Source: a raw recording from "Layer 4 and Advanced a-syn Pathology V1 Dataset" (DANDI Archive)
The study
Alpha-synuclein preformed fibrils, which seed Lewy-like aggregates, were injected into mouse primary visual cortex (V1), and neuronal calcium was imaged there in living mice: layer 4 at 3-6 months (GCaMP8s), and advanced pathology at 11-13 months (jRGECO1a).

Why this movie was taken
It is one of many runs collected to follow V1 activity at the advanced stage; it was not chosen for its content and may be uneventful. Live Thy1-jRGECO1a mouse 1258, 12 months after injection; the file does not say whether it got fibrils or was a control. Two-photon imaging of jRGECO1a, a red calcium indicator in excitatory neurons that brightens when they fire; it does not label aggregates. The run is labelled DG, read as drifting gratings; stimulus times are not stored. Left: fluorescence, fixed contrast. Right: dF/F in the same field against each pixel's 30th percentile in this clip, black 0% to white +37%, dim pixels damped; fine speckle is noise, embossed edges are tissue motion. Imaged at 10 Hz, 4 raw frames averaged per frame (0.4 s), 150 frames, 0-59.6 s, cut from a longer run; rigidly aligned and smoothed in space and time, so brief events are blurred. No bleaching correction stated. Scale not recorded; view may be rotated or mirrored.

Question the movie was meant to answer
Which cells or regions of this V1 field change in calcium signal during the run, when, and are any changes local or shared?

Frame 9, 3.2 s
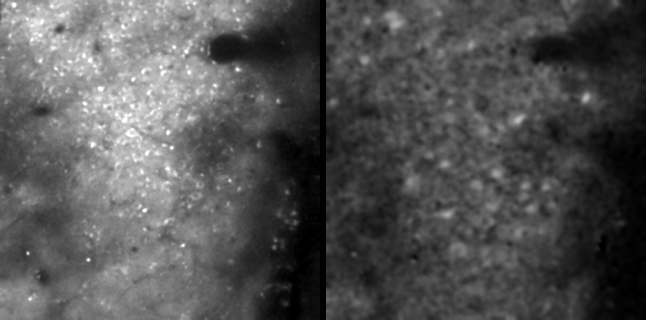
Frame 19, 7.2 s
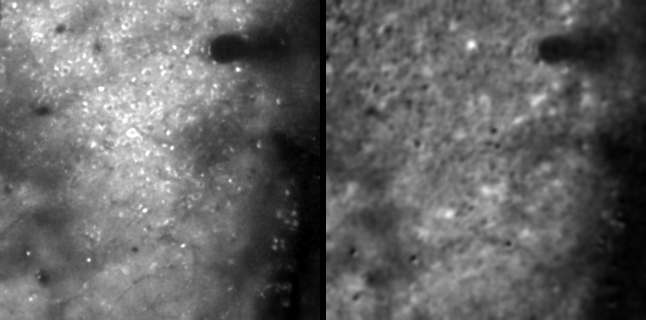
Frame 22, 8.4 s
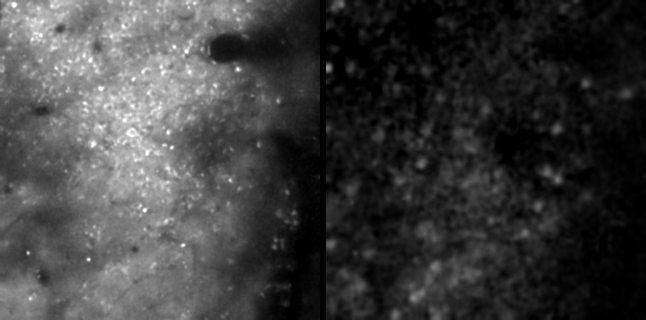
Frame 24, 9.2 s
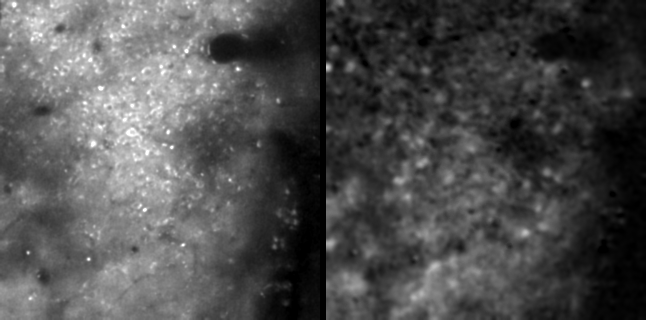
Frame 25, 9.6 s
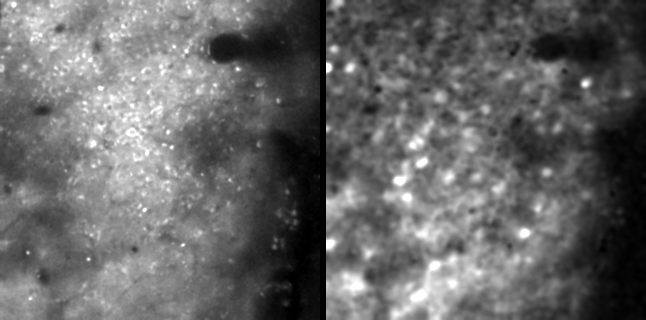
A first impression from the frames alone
One below-vessel neuron keeps the 4 s beat, often just before waves and even when the ensemble skips. Seen: a source at the same site is up at about 3.2, 4.8, 11.2-12.8, 15.2-15.6, 19.2-20.4, 35.6, 39.6, 44.0, 47.2-47.6 and 56.0 s. Nearly all these times lie between about 0.8 s before and 0.8 s after a 4 s beat. It leads the waves cresting at 16.0, 36.4 and 40.4 s and fades as the ensemble fires at 16.0 s. It also fires near 12, 20, 48 and 56 s, when no wave occurs. Its immediate neighbour is up at 18.0-18.4, 20.4, 22.0 and 49.2 s, mostly off that phase. Inference: this cell may report the stimulus transition, or anticipate it, more faithfully than the ensemble. A clock continuing through skipped waves supports external pacing with gated recruitment. It is not active on every beat, and the phase was chosen after looking.

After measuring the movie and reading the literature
One visual neuron keeps a 4-second beat
One brain cell in the mouse visual cortex lit up at nearly the same moment on 11 of 15 four-second cycles, and because many other cells in this and five other runs share the 4-second rhythm, it is most simply an ordinary response to a repeating stimulus, although stimulus times are missing and this could not be tested directly.

What could not be tested comes first: stimulus times and directions are not stored and no run without stimulus was offered, so cause is inferred.

A single neuron beside a vessel in mouse V1 brightens on a strict 4-second beat. After background subtraction it peaks on 11 of 15 beats with a phase SD of 0.15 s. The rhythm survives a search over periods (p=0.0004 or less) and over all 150 sources (p<0.0025). It falls little when motion and global signal are regressed out (4 s R2 0.374 to 0.313), and the neighbour has no such rhythm. The observation holds; two on-beat events, at 27.7 and 51.6 s, were missed.

The meaning is probably ordinary. Mean spectra peak at 3.95-4.00 s in six of six runs from three mice, and 17 to 83 of 150 sources per run lock to it. About twenty sources lock as strongly in each of two other runs. The simplest inference is a grating cycle and a response at fixed latency. Weak points: a common phase on the recording clock is only suggestive (p=0.13, or 0.014 weighted; 8516 is off), and placebo regions carry some of the rhythm. Because 4.00 s is exactly ten averaged frames, averaging, smoothing or video coding was considered. It should fix the phase to the clip, which is not found (p=0.25), and frame-to-frame change in this movie has almost no 4 s component (R2 0.04). It could not readily make a 7-30% change in one compact source. The clip holds only 15 beats and the time smoothing blurs latency, so sub-0.4 s timing is soft.

Anticipation is not supported. The cell leads waves on five of five shared beats by 0.48-0.92 s, but keeps its time on six beats without any wave, and the timings correlate at only 0.12. It answers 11 beats where the ensemble answers 9, with less jitter.

One feature remains. The cell's four misses are exactly the four beats with an early wave. Five other selected early-phase cells share the deficit (p=0.002), but among all 16 other phase-matched cells only nine do (p=0.077). Local structure stays near normal at the misses at 24 and 32 s. Pre-emption by the ensemble is possible, but opposite direction preference is simpler and the grouping was made after looking.

Stimulus-locked V1 neurons in Thy1-jRGECO1a mice are published (PMC6181368). No source paper was found. Treatment is unknown, so nothing here bears on alpha-synuclein.

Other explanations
1. Anticipation of wave or stimulus: about 4%. The cell keeps its time on 6 beats without a wave, and the timing of cell and wave on the 5 shared beats correlates at 0.12 (too few to exclude coupling). The lead is expected from two different phases of one cycle. Stimulus anticipation proper is untestable without onset times.
2. An early wave pre-empting the response, in addition to stimulus drive: about 8%. For: 4 of 4 misses fall on early-wave beats and 11 of 11 other beats respond. Five other selected early-phase cells are lower there (5 of 5, deficit 1.20 SD, exact p=0.002). Against: the cells were chosen by 4 s power, which favours cells sharing the pattern, and the beats were grouped after looking; in all 16 other phase-matched cells only 9 are lower (deficit 0.35 SD, p=0.077). Opposite direction preference would look the same.
3. Focus shift at waves hiding the cell: about 7%, for the misses only. For: global fluorescence dips after waves. Against: local structure stays at 0.99-1.04 of its mean projection at 23.2-24.4 and 31.2-32 s, SD 0.026.
4. Processing artefact: 4.00 s is exactly 10 averaged frames, so a codec or averaging cycle of 10 frames is a rival, about 3% for this cell. For: frame difference has 4 s R2 of 0.19 and 0.21 in 8709 and 8436 (strong real responses would do this too), and placebo ROIs show excess. Against: R2 is 0.02-0.12 in the other runs, 0.04 here; a codec cycle should fix the clip-clock phase across runs, which is not found (p=0.25); and the cell's events are local, 7-30%.
5. Merged neighbours or neuropil: about 3%. 6. Chance selection: under 1%.

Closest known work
Nearest: PMC6181368 (opened, passages): Thy1-jRGECO1a V1 neurons give tuned responses to drifting gratings in eight directions. Same reporter family and stimulus-locked single cells; differs in anaesthetised characterisation mice, known stimulus times and no wave comparison. Left as new: only the match between one cell's misses and early waves, which is post hoc.
PMC7092962 (opened, passages): the fraction and strength of grating-responsive V1 neurons vary with depth; differs in dye, mice and purpose.
PMC10849505 (opened, passages): V1 L2/3 activity at the time of an omitted element, and gray-period ramping present at baseline. Closest to the anticipation reading; no omission is known here.
PMC8643497 (opened, passages): fibril-seeded mice show hyperactivity and increased synchrony in S1; differs in area, injection site and whisking.
PMC12094227 (abstract only): omitted images elicit no discernible spiking in visual cortex.

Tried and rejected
Wave prediction by timing: correlation 0.12 on 5 shared beats. Stronger response on non-wave beats: difference 10.5% dF/F, p=0.03, but carried by the four failed beats and confounded by larger early events. Repeating direction sequence from population vectors: none usable in 15 beats. Matching the same cell in 8709 and 8703: different fields. A group-wide early-wave deficit: p=0.077 in 16 phase-matched cells. A firm common clock phase across runs: p=0.13 unweighted. The binomial p of 1e-6 for a 0.9-1.7 s window is dropped, since the window was drawn from the same data. A check returned nothing and was rerun as a check.

